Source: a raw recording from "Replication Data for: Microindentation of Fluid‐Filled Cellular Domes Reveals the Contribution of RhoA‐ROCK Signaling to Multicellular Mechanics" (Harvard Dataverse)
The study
The authors indent fluid-filled domes, places where a cultured cell monolayer lifts off the dish, with a micro-tensiometer to examine RhoA-ROCK signalling in multicellular mechanics. Cell type and species are not stated; a lab sheet suggests iPSC-derived choroid-plexus-like epithelium (inferred).

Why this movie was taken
It is one recording of a permeability assay with 4 kDa dextran, in which nine fields were each filmed twice at '0hr' and twice at '2hr' of Rho activation, with no untreated time-matched control. This is field 7, third of its four recordings, labelled '2hr' and begun 160 min after the first baseline began. The drug is probably Rho Activator II (inferred); dose and times of drug and dextran addition are not recorded. Live top view, one confocal plane, 4x/0.2 NA, 3.04 µm/pixel, field 3.1 mm wide. Grey is 488 nm-excited fluorescence, inferred to be dextran; darker means less dye in the optical section. There is no recorded cell label, domes are not annotated and the bright specks are unidentified. 7 frames, 86 s apart, 0 to 518 s; no stimulus recorded during filming. Contrast is fixed within the movie, with the brightest specks clipped; brightness cannot be compared between movies.

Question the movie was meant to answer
Does the dextran signal in and around the domed monolayer change over about 9 min at nominal 2 h of Rho activator, and where?

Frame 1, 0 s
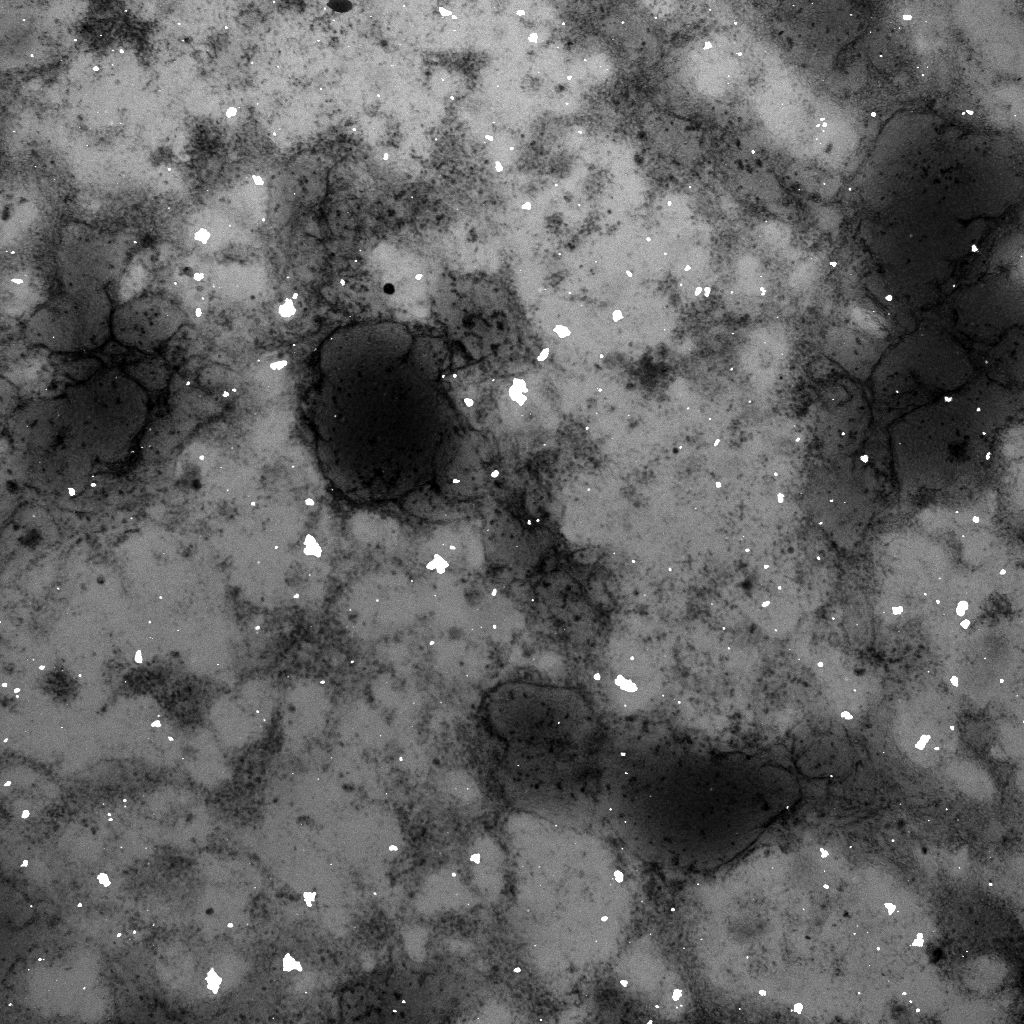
The system is an epithelial monolayer, probably choroid-plexus-like, that has lifted off the dish in places to form fluid-filled domes. In other dome-forming epithelia, cells pump ions from the apical to the basal side, water follows, and tight junctions hold the fluid beneath the sheet under pressure (PMC10690596). RhoA, acting through ROCK, raises actomyosin tension, which can stiffen the sheet but also strain its junctions. The 4 kDa dextran is small enough to report paracellular leak: if junctions open, dye should enter the fluid under the domes.

At nominal 2 h of Rho activation, several regions still largely exclude dye. The clearest is an oval about 0.45 by 0.55 mm near the centre, darkest in its interior, where the signal is only about a tenth of that over flat monolayer, as expected where a raised sheet encloses dye-poor fluid. Similar dark areas lie toward both sides and below, so these are probably domes still standing with a working barrier. The thin dark lines around and across them are probably folds or crowded cell ridges that displace dye. The brighter areas between are probably flatter monolayer under dyed medium, though dye beneath the cells could contribute. Sheet height also sets the signal in this thick optical section, so one frame cannot separate tight junctions from tall domes.

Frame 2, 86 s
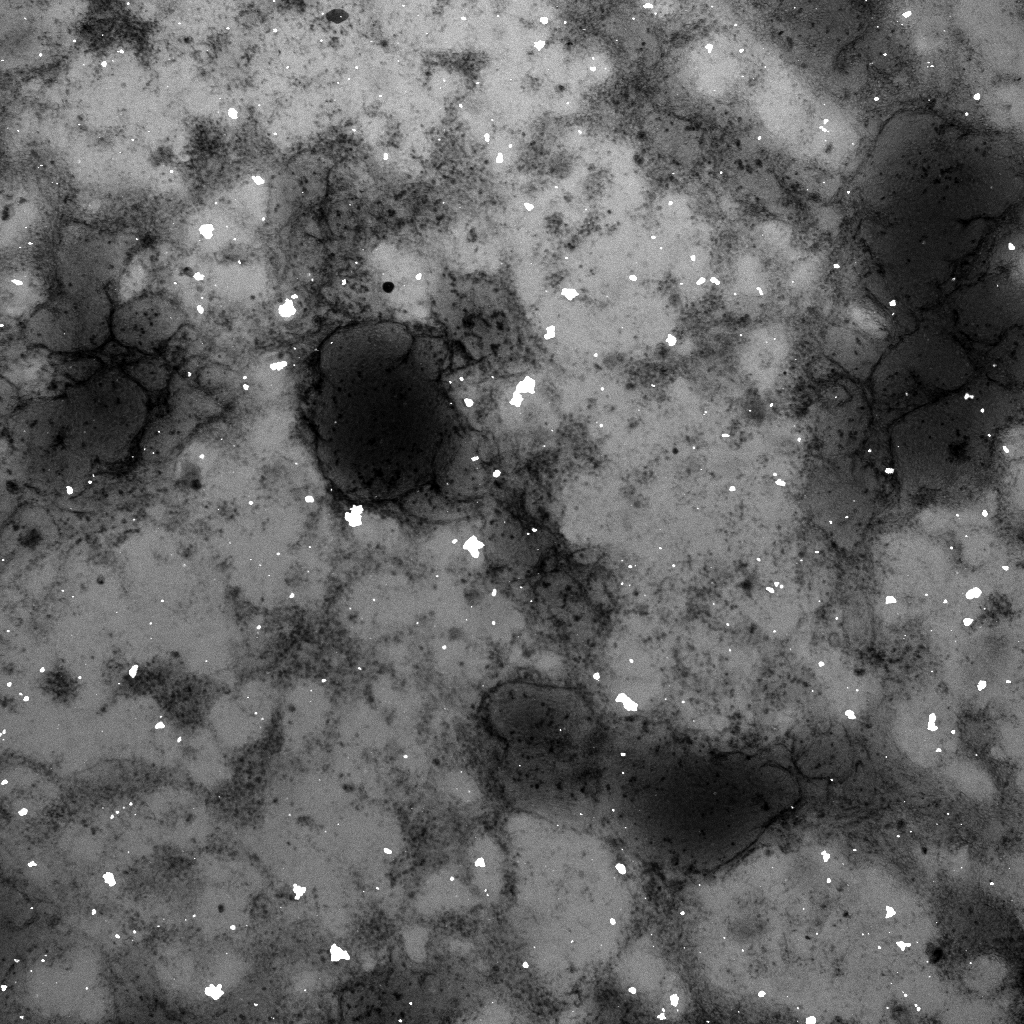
The domes kept their form over these 86 s. The central oval, the paired domes below it and the clusters on either side keep the same outlines, creases and dark interiors, and none abruptly fills with dye. The larger dome of the pair is about 5% brighter relative to the flat monolayer, but the central dome rises by 3% in the same step as the whole field brightens slightly, so one step cannot yet show dye entry. Dextran of 4 kDa diffuses at about 150 µm²/s in water (PMC3821608), so it needs roughly five minutes to cross 300 µm, and this interval is too short to exclude a breach at one edge that is still spreading. A torn dome should have sagged by now, which argues against sudden collapse. The unchanged folds also give no sign of a new contraction.

The most obvious change lies outside the sheet. Several bright specks shifted by 100 µm or more, while others stayed put, so the movers are probably loose particles or dye aggregates carried by the medium. A dark smudge right of the central dome faded and a similar one appeared about 0.3 mm away, more likely a drifting object's shadow than a local change in the epithelium.

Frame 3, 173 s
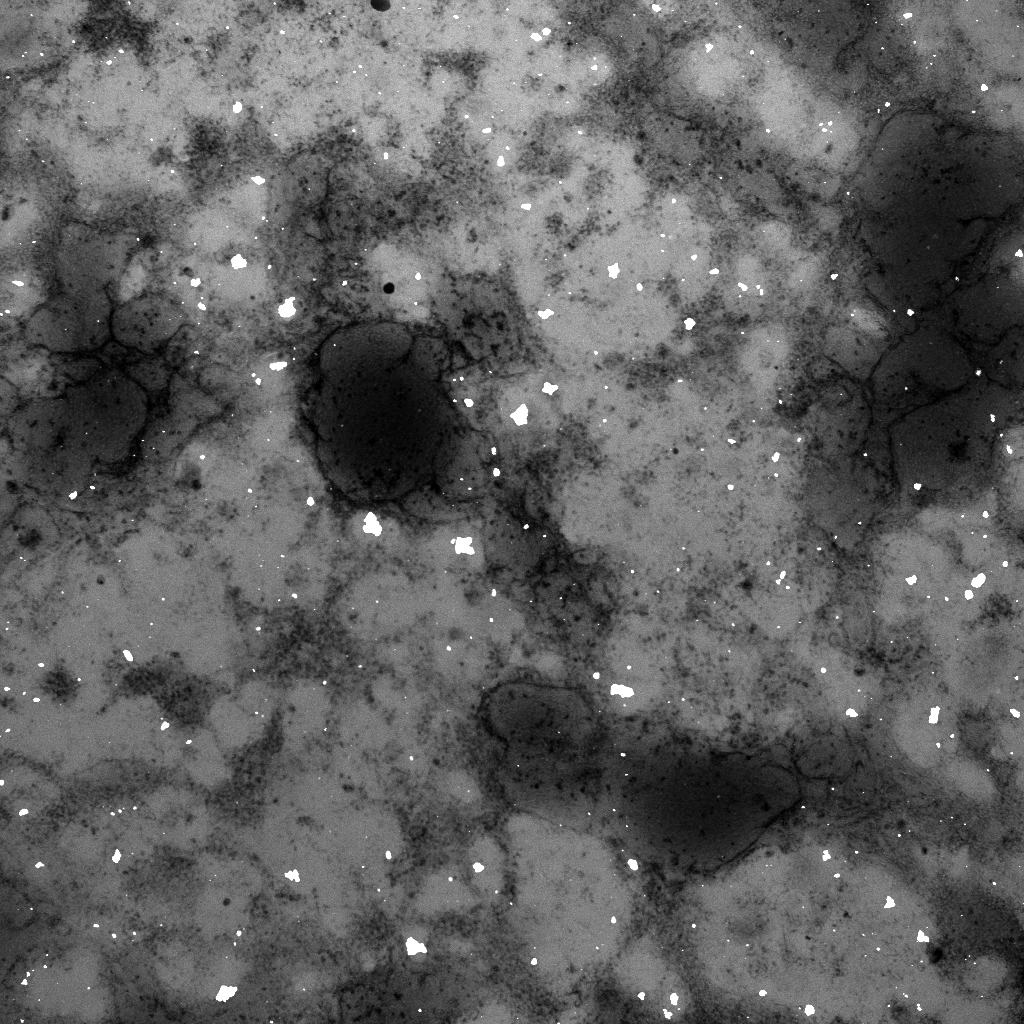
The epithelial barrier shows no sudden failure after almost three minutes. The central dome, the pair below it and the side clusters keep their dark interiors, rims and folds, with no bright front spreading in from an edge and no visible sagging. The larger dome of the pair, however, stays about 4% brighter than at the start relative to the flat monolayer, although the field as a whole has dimmed again, and the central dome has returned almost to its first level. This could be the start of slow dye entry into one dome, or a slight lowering of its roof. Because 4 kDa dextran needs several minutes to cross a few hundred micrometres, a breach at one margin should by now show as a bright edge, and none does. Sustained Rho-driven tension is compatible with the steady outlines, but the frames do not measure it.

Movement remains in the medium. Some specks travelled 100 to 200 µm in differing directions while others stayed, probably attached. The dark smudge right of the central dome shifted about 100 µm further from it while the tissue stayed fixed, strengthening its reading as a drifting object.

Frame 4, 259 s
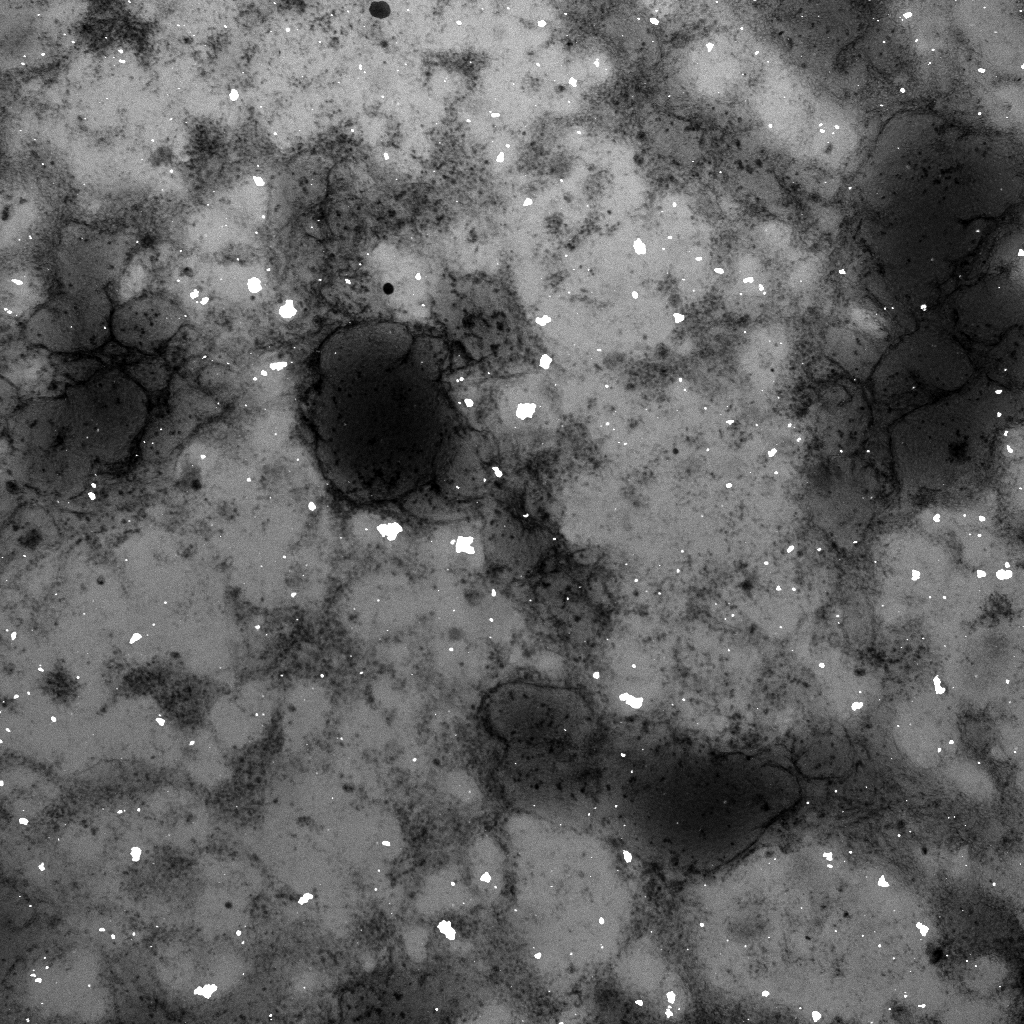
The epithelium keeps its shape for more than four minutes, but the pair of domes below the central one is slowly brightening. Relative to the flat monolayer, the larger of the two is now about 8% above its first level and its smaller neighbour about 4%, still only 22% and 30% of the signal over flat cells. The rise is strongest in the dark core and has no front moving in from a margin, so dye may be seeping across the whole sheet, or the roof may be settling slightly and admitting dyed medium into the optical section. The right cluster's lower lobe, as dark as the larger dome to begin with, has not brightened, so the change is local rather than a shift of the whole image. Outlines and folds show no collapse or re-folding.

The flatter tissue is stable. Its dark, grainy patches keep their shape down to dots about 20 µm across, probably individual cells or small clumps that exclude dye where the sheet rises into the optical section. The smooth, rounded bright areas between them also persist. They may be dyed medium over lower cells, but dye-filled blisters would look similar, so a leak earlier in treatment cannot be excluded.

Loose material accounts for the obvious movement: some specks travelled 50 to 100 µm, including one beside the central dome, while a close neighbour stayed put. That suggests drift in the medium, not tissue contraction.

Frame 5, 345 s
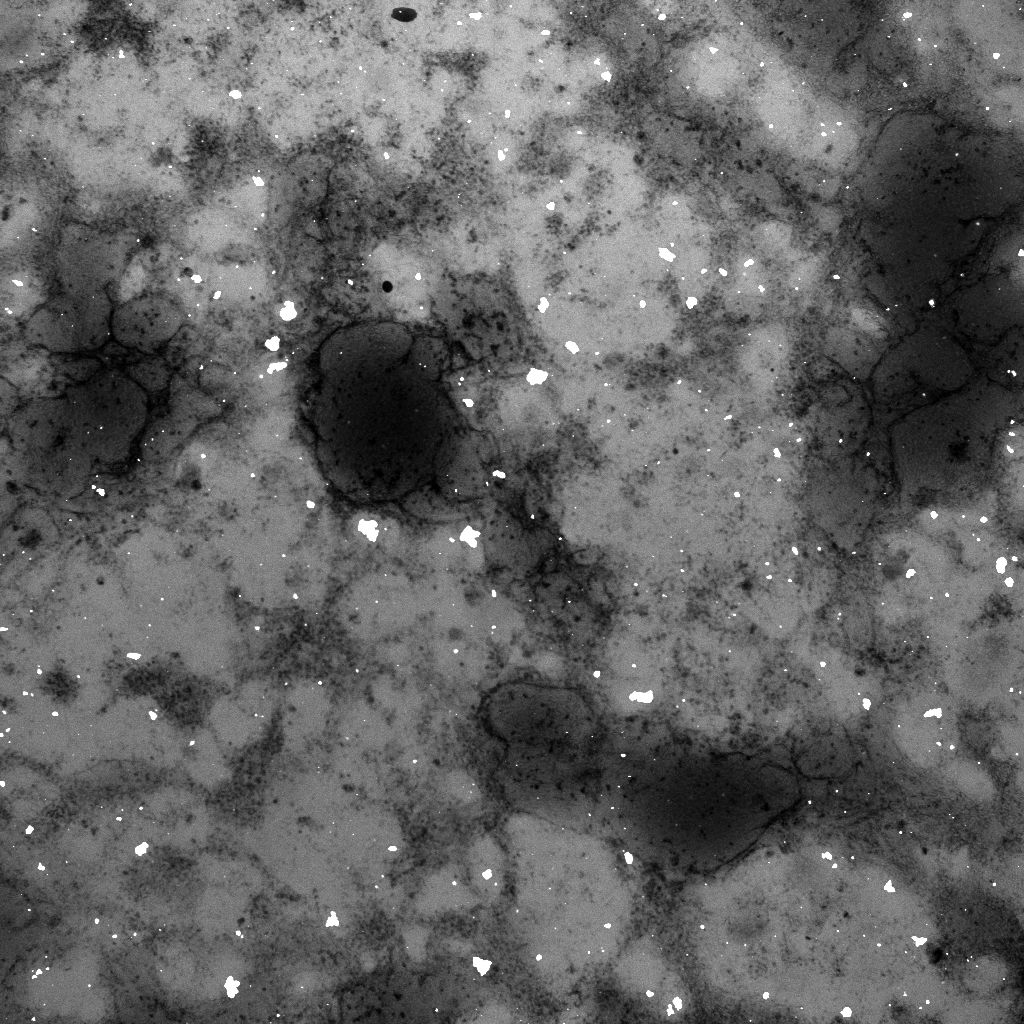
The domes still stand at nearly six minutes, but dye signal is rising inside some of them. The larger dome of the lower pair is now about 12% above its first level relative to the flat monolayer, the smaller about 7%, and the upper lobe of the right cluster about 4%. The same cluster's lower lobe has not risen, so neighbouring lobes behave differently. Slow paracellular leak into some cavities would do this, and so would a slight lowering of their roofs.

The central dome's core is also a little brighter, but this frame is brighter overall, so its rise is less certain. It stays darkest in its middle and lighter in its upper lobe, beyond a crease, with no dye front advancing between the two. Over this time 4 kDa dextran could diffuse about 300 µm through free fluid, so a concentration gradient within one open cavity should have softened. The graded shading therefore more likely reflects sheet height, with the taller middle displacing more dyed medium from the optical section, although the lobe could be a separate, sealed pocket.

Rims and creases stay in place, so no new contraction is visible under Rho activation. Large specks drift roughly 50 to 150 µm in differing directions, and a dense dark body at the upper edge moves about 75 µm, while the tissue around them stays fixed. These are probably loose material in the medium.

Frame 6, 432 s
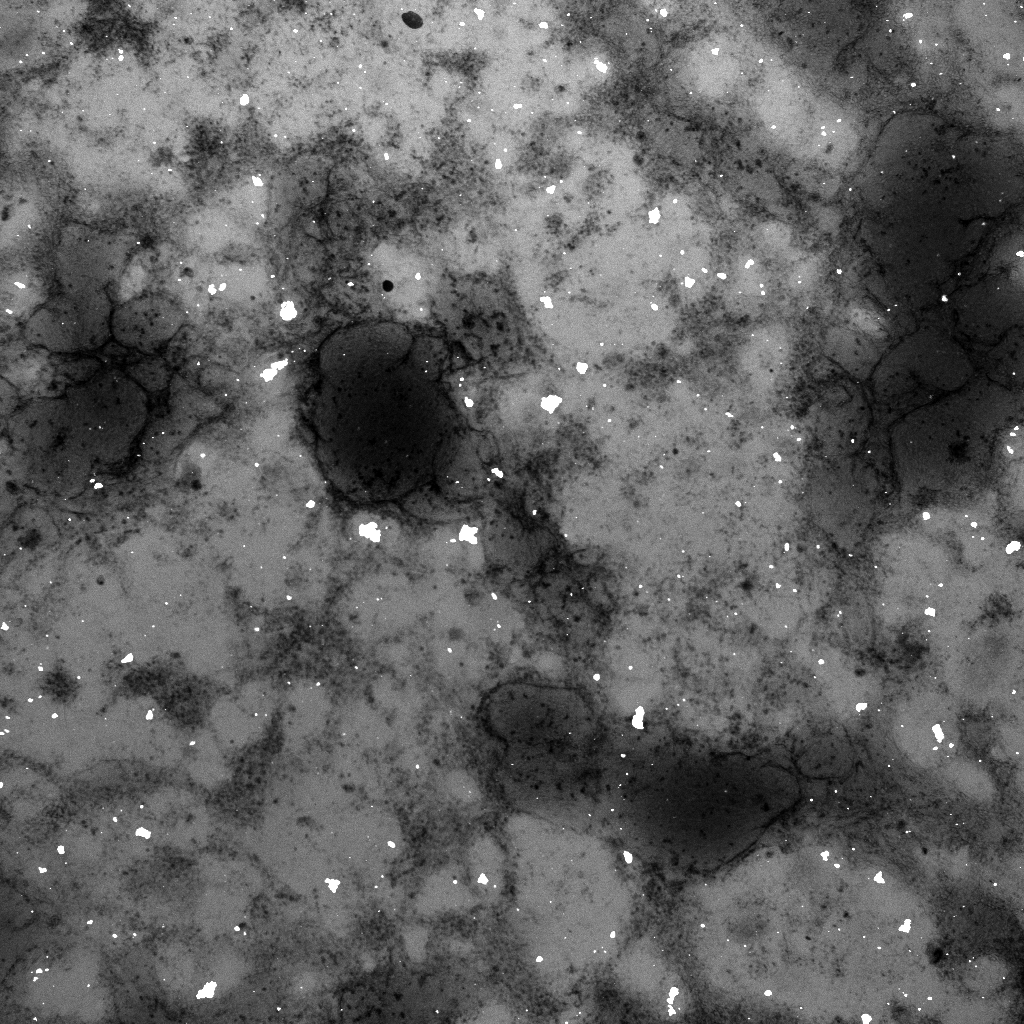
The domes still stand at just over seven minutes, with the same rims and creases, and the dye rise inside some of them persists. The field is now as bright as at the start, so the comparison is direct: the larger dome of the lower pair is about 12% above its first level, the smaller about 6%, the upper lobe of the right cluster about 4% and the central dome about 6%, while the right cluster's lower lobe is slightly darker. In other dome-forming epithelia, volume reflects a balance between ion-driven fluid uptake and loss through leaks. Fixed outlines suggest that fluid volume is not falling fast, but slow dextran entry, or a small drop in roof height, now fits better than a perfectly closed barrier. Dome height and Rho-driven tension are not measured.

One local brightening is not dye entry: the small dark smudge over the bright area below the right cluster has moved about 0.26 mm onto a neighbouring grainy patch. The cell texture and borders it uncovered are unchanged, so it is probably a shadowing object drifting past. Nearby specks moved about 90 to 130 µm in differing directions, and two beside the central dome came together, while clumps at its lower edge barely moved and are probably attached. This motion probably helps mix the medium, making local dye depletion a less likely reason for the dark domes.

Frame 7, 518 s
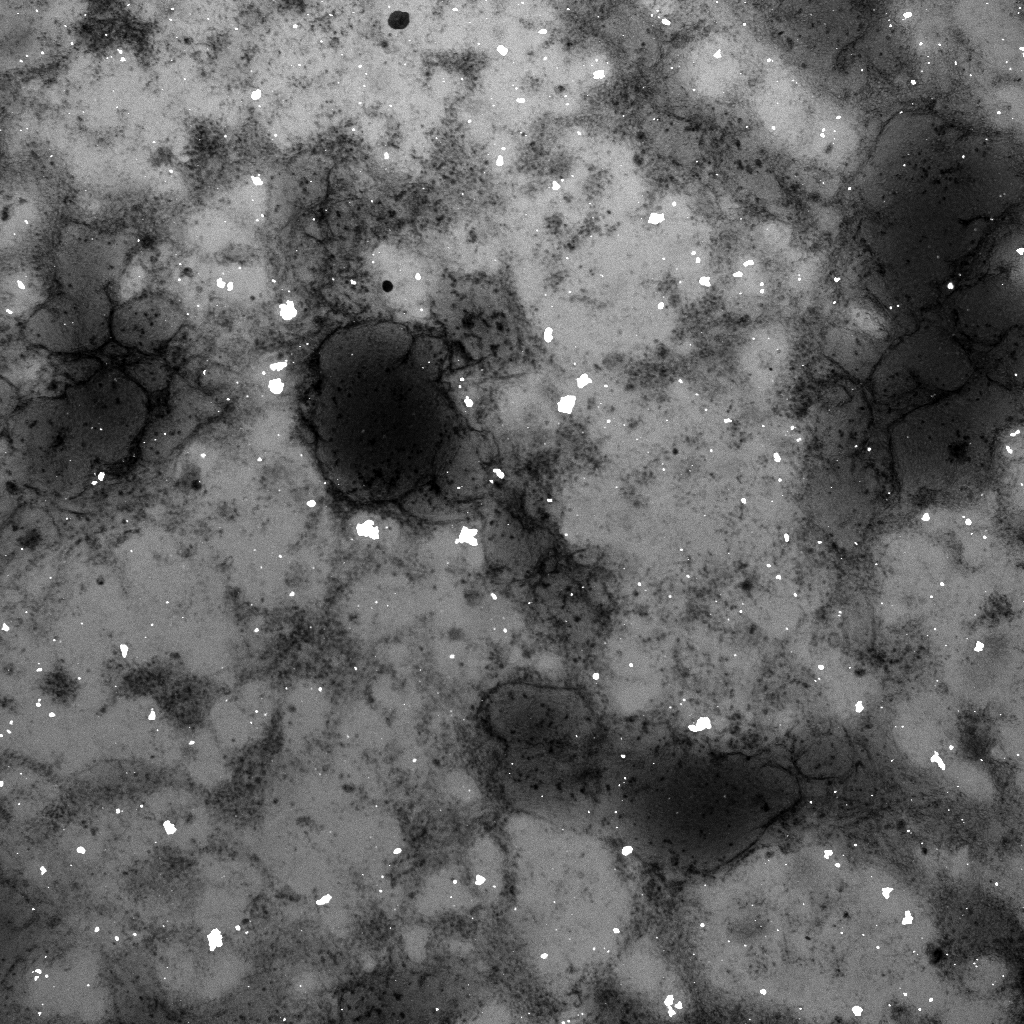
The monolayer reaches the end of nearly nine minutes with its domes standing but less dye-free than at the start. Relative to the flat monolayer, the larger dome of the lower pair has brightened by about 14% and the smaller by about 8%. The upper lobe of the right cluster is up about 6% and the left cluster about 3%. The central core is up by several per cent, although its outer slopes have darkened slightly. The right cluster's lower lobe has not risen, and the flat tissue is unchanged. Rims and creases stay fixed and no dye front enters, so the pattern fits slow entry of dextran across the whole sheet of some domes, or a slight lowering of their roofs; a small drift of focus may add to it. The interiors remain far below the surrounding signal, so the barrier is still largely intact. Neither tension nor RhoA activity is measured here, so neither the stable outlines nor the rise can be credited to the drug.

Below the right cluster, a dark smudge lifted from a grainy patch, leaving its cells in place, and reappeared about 0.3 mm away. A nearby speck moved the same general way by about 180 µm, which fits a drifting shadow better than altered dextran uptake. The two specks that met beside the central dome have separated again, so their contact was probably passing.

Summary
The system is a cultured epithelium, probably choroid-plexus-like, that lifts off the dish over trapped fluid. In other dome-forming epithelia, apical-to-basal transport fills the space under the sheet (PMC10690596) and tight junctions hold the fluid there. Mature choroid plexus carries its Na,K-ATPase apically (PMC11048166) and secretes mainly the other way, so what fills these domes is unknown.

From 0 to 518 s, the central dome, the pair below it and the clusters on either side kept their outlines and folds; none collapsed. Yet several interiors slowly brightened relative to the flat monolayer, most clearly the larger dome of the pair, from about 20% to 23% of the flat signal. The rise was strongest in its dark core and came without an advancing front. Slow dextran entry across the whole sheet would do this, and so would a small drop in roof height.

The obvious movement was in the medium. Specks drifted in differing directions, and what looks like one dark object crossed the field in seven steps, from beside the central dome at 0 s to below the right cluster at 518 s, about 1.5 mm away, shading unchanged cells as it passed.

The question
Yes, in places, and slightly. Between 0 and 518 s the signal rose by about 14% in the larger dome of the pair, 8% in the smaller, 6% in the right cluster's upper lobe and 3% in the left cluster. The central core rose by several per cent, less certainly. The right cluster's lower lobe did not rise, and flat areas stayed within about 1%. A later recording of the same field shows the pair still brightening over 20 minutes, so this is a trend rather than a flicker. Sudden dome failure is excluded by eye; slow leak is not. The rise cannot be assigned to Rho: other treated fields show anything from no rise to about 6%, and a baseline field shows rises of about 3 to 6%. With one thick optical section, slight focus drift, unknown dye-addition time and no untreated time-matched control, the movie does not give junction permeability.

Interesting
1. Lobes separated by folds behave differently: the right cluster's upper lobe brightened from 0 to 518 s while its lower lobe did not. They could be sealed pockets with unequal leak, or one cavity whose roof settles unevenly. Confidence is fairly high in the pattern, low in the cause. Z-stacks over time, then dye microinjected into one lobe, would separate these.

2. Smooth, rounded bright areas persist beside grainy, dye-excluding patches. They could be flat monolayer, or blisters that already leaked. Confidence in either is low. A membrane label with side-view sections, and imaging from the moment dextran is added, would separate them.

3. A dense, dye-excluding oval body near the upper edge, roughly 60 to 75 µm long, drifted and turned throughout. It could be a shed cell clump or closed epithelial vesicle, or simply debris. Confidence is high that it moved, low about its identity. Nuclear, viability and ZO-1 staining would tell, and counts in untreated cultures would show whether shedding depends on Rho activation.

